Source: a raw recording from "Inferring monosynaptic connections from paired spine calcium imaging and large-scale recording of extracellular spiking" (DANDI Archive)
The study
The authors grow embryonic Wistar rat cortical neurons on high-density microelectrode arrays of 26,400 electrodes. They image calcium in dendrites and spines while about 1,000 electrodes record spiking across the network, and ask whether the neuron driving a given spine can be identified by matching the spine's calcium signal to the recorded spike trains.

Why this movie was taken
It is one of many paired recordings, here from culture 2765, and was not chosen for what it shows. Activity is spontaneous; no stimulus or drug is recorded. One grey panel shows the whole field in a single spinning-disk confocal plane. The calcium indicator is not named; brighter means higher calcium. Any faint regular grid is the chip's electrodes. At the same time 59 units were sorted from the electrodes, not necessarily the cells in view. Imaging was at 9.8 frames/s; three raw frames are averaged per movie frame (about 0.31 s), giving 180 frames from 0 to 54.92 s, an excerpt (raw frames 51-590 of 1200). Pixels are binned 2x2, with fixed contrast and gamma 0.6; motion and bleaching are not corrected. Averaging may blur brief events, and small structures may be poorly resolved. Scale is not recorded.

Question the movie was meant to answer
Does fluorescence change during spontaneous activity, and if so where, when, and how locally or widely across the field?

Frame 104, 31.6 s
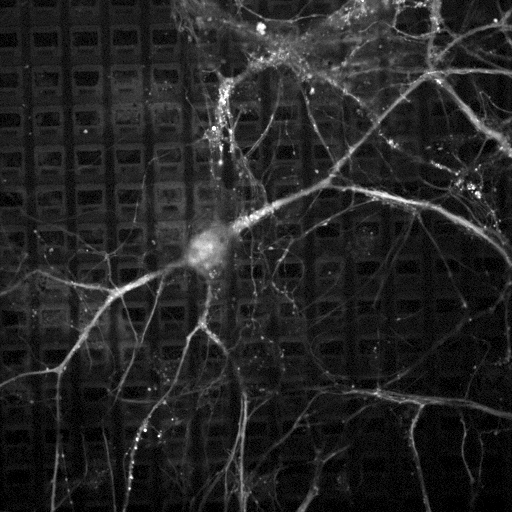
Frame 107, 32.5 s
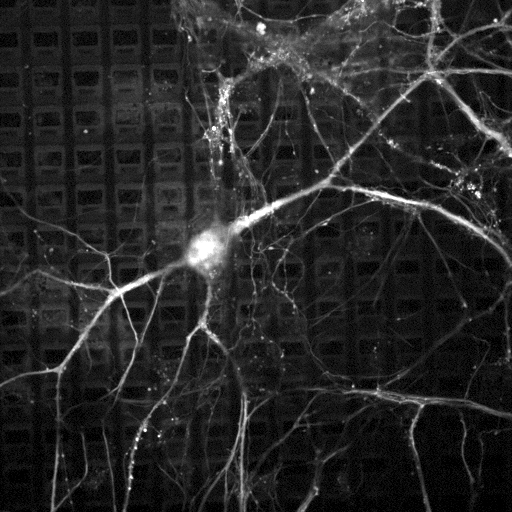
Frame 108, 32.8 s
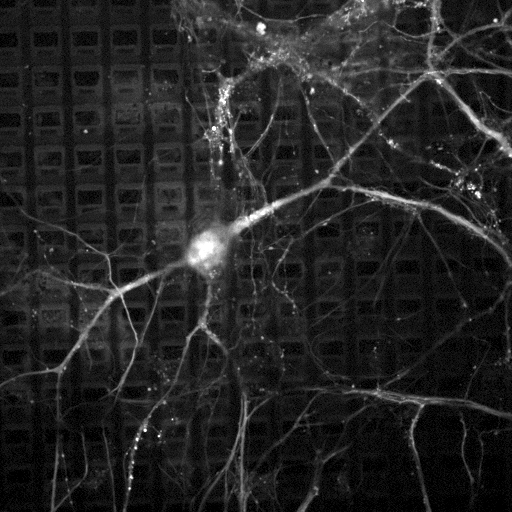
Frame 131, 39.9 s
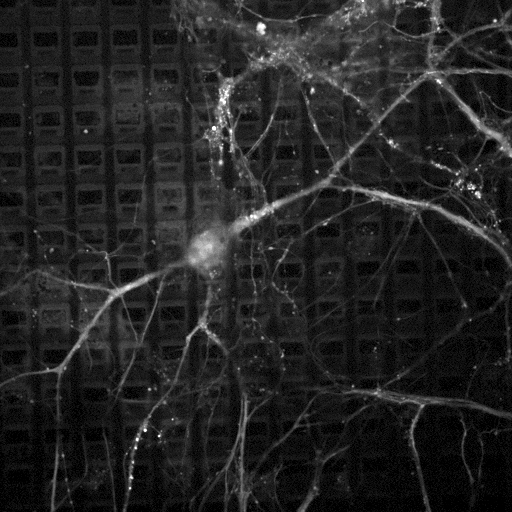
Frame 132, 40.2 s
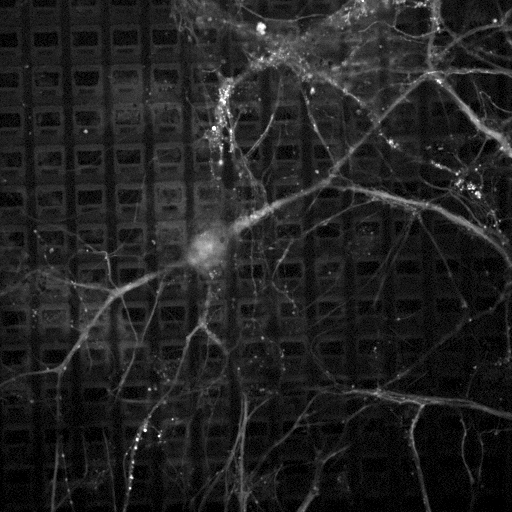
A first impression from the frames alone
A thin process near the opposite dendrites follows a different rule: strong in the two long events, mostly silent in a small whole-tree event. In the frames, this process is bright at 32.5, 32.8 and 46.9 s, when calcium had built up over several frames. At 32.8 s it keeps about two thirds of its rise while thicker dendrites beside it have dimmed more. At 39.9 s it stays mostly dim while those dendrites brighten. Surface-to-volume ratio predicts that a thinner process clears faster, so clearance alone does not explain this. It could be another cell's neurite recruited late, this cell's own axon, or a branch of this cell that spikes invade or charge with calcium only during trains. The last option is the most interesting, because the process seems to pass close to the dendritic branch point, but no junction is resolved.

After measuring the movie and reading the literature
A thin fibre follows its own burst pattern
A thin fibre crossing one neuron's dendrites joined 15 of that neuron's 17 calcium events but by largely unrelated amounts, most likely because it belongs to another cell, though its origin was not seen.

The decisive anatomical test, tracing this fibre to its cell body, cannot be run on one focal plane. What follows concerns one process in one movie, and its ownership is inferred.

A thin neurite crosses the imaged neuron's dendrites at a fork. The first reader saw that it kept its calcium at 32.8 s and stayed mostly dim at 39.9 s. Both are confirmed: it keeps 69% of its rise at frame 108, against 21% in a similarly thin dendrite, and at frame 131 its lower part does not rise while that dendrite does. Its decay is slower in 8 of 8 events measured, so slow kinetics is part of the persistence, along with a later start in the long event.

The proposed rule, strong in long events and silent in small ones, fails. The tree rose in 17 of 17 events and the lower thin segment in 15, including small events at frames 15, 79 and 162; it was absent at 84 and 131. Among all 13 event pairs matched for tree and soma peak, 11 differ more than twofold in the process and none do in two control dendrites. Correcting for decay and overlap weakens this to 6-9 of 11 pairs, still none in controls. The clearest pair, frames 84 and 162, has nearly equal influx in tree and soma but 2 and 146 in the process.

Other measurements go the other way. Integrated signals in process and tree correlate at 0.82, much of it from one large event. Activity history of the imaged cell explains 49-65% of the process's signal, though 93-99% of its own branches. The process also narrows in brightness away from the fork, as branches would.

Segments on both sides of the dendrite follow one pattern (r 0.97-0.99), and the path runs straight through to the left edge. Another neuron's neurite is therefore most likely, about 80%; a variably charged branch or this cell's axon remains possible.

Frame averaging and binning cannot easily produce it, since all structures share the same frames, and further averaging preserves the pattern. The excerpt limits the count to 17 events. Averaging does hide the exact onset order, and binning may hide a junction.

One missed detail: about 35 px above the crossing glowed separately from frame 119 to about 147, cause unknown.

Neurites with independent patterns are clear in one of four other movies and plausible in another. Overlapping neurites contaminating calcium signals in culture are already described (PMC11452489). The source paper could not be read. This is an ordinary finding: a useful warning against assigning a neurite by where it touches.

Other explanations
1. A branch of this cell, invaded or charged variably (about 10%). For: taper away from the fork, largest in the longest event, L1-soma influx r 0.87. Against: frames 84 and 162 have similar tree and soma influx but 2 and 146; history models leave 35-51% of variance unexplained. Stochastic invasion (PMC13050696) could evade both tests, but segments on opposite sides of the dendrite would have to vary together at r 0.97-0.99.

2. This cell's own axon (about 8%). For: slow decay, like the soma. Against: the same matched pair; two opposite arms at one dendritic point.

3. Slower clearance alone (below 1% as a full account). Slower decay is real (8 of 8 events), but cannot erase rises at 84 and 131. Decay correction leaves the difference.

4. Background, saturation, drift, bleaching or frame averaging (about 1%). Against: local background subtracted, clean path except at the crossing, same frames averaged for all structures; averaging again by two preserves L1-FU r 0.98, L1-Dd 0.71.

5. Mixed pixels: true below the bend (L2 = 0.73 L1 + 0.29 N, R2 0.98), not used for the claim.

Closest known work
Nearest: PMC11452489 (passages opened), spontaneously active cultured neurons; states that bodies, dendrites and axons of neighbours overlap and contribute calcium transients to one ROI. Same: the overlap problem. Different: it does not separate one crossing process by event sizes. What is left as new is only this example.

PMC12121936 (passages opened): groups neurite ROIs of one neuron by correlated activity. Same logic; in vivo CA1 axons.

PMC4815764 (passages opened): rat cortical cultures, varied sub-population patterns across bursts. Same: variable recruitment; electrodes, not neurites.

PMC3862581 (passages opened): axons favour dendritic crossings in hippocampal culture. Same geometry; no activity.

PMC13050696 (passages opened): review of variable spike invasion of branches; supports rival 1, in pyramidal apical and tuft dendrites.

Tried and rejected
- 'Only long events recruit it': rejected; small events at 15, 79 and 162 do, two-frame events at 84 and 131 do not.
- Full-trace correlation detector: failed on the known process; replaced by event sizes.
- Three-component NMF: did not isolate the process.
- Raw area ratios: unstable where events overlap; replaced by decay-corrected influx.
- Permutation p below 1/20,000 for L1-FU residuals: shows shared pattern between segments, not separate cell identity.
- Naming a parent cell: other structures share part of the pattern (r 0.85-0.92), which is not enough.

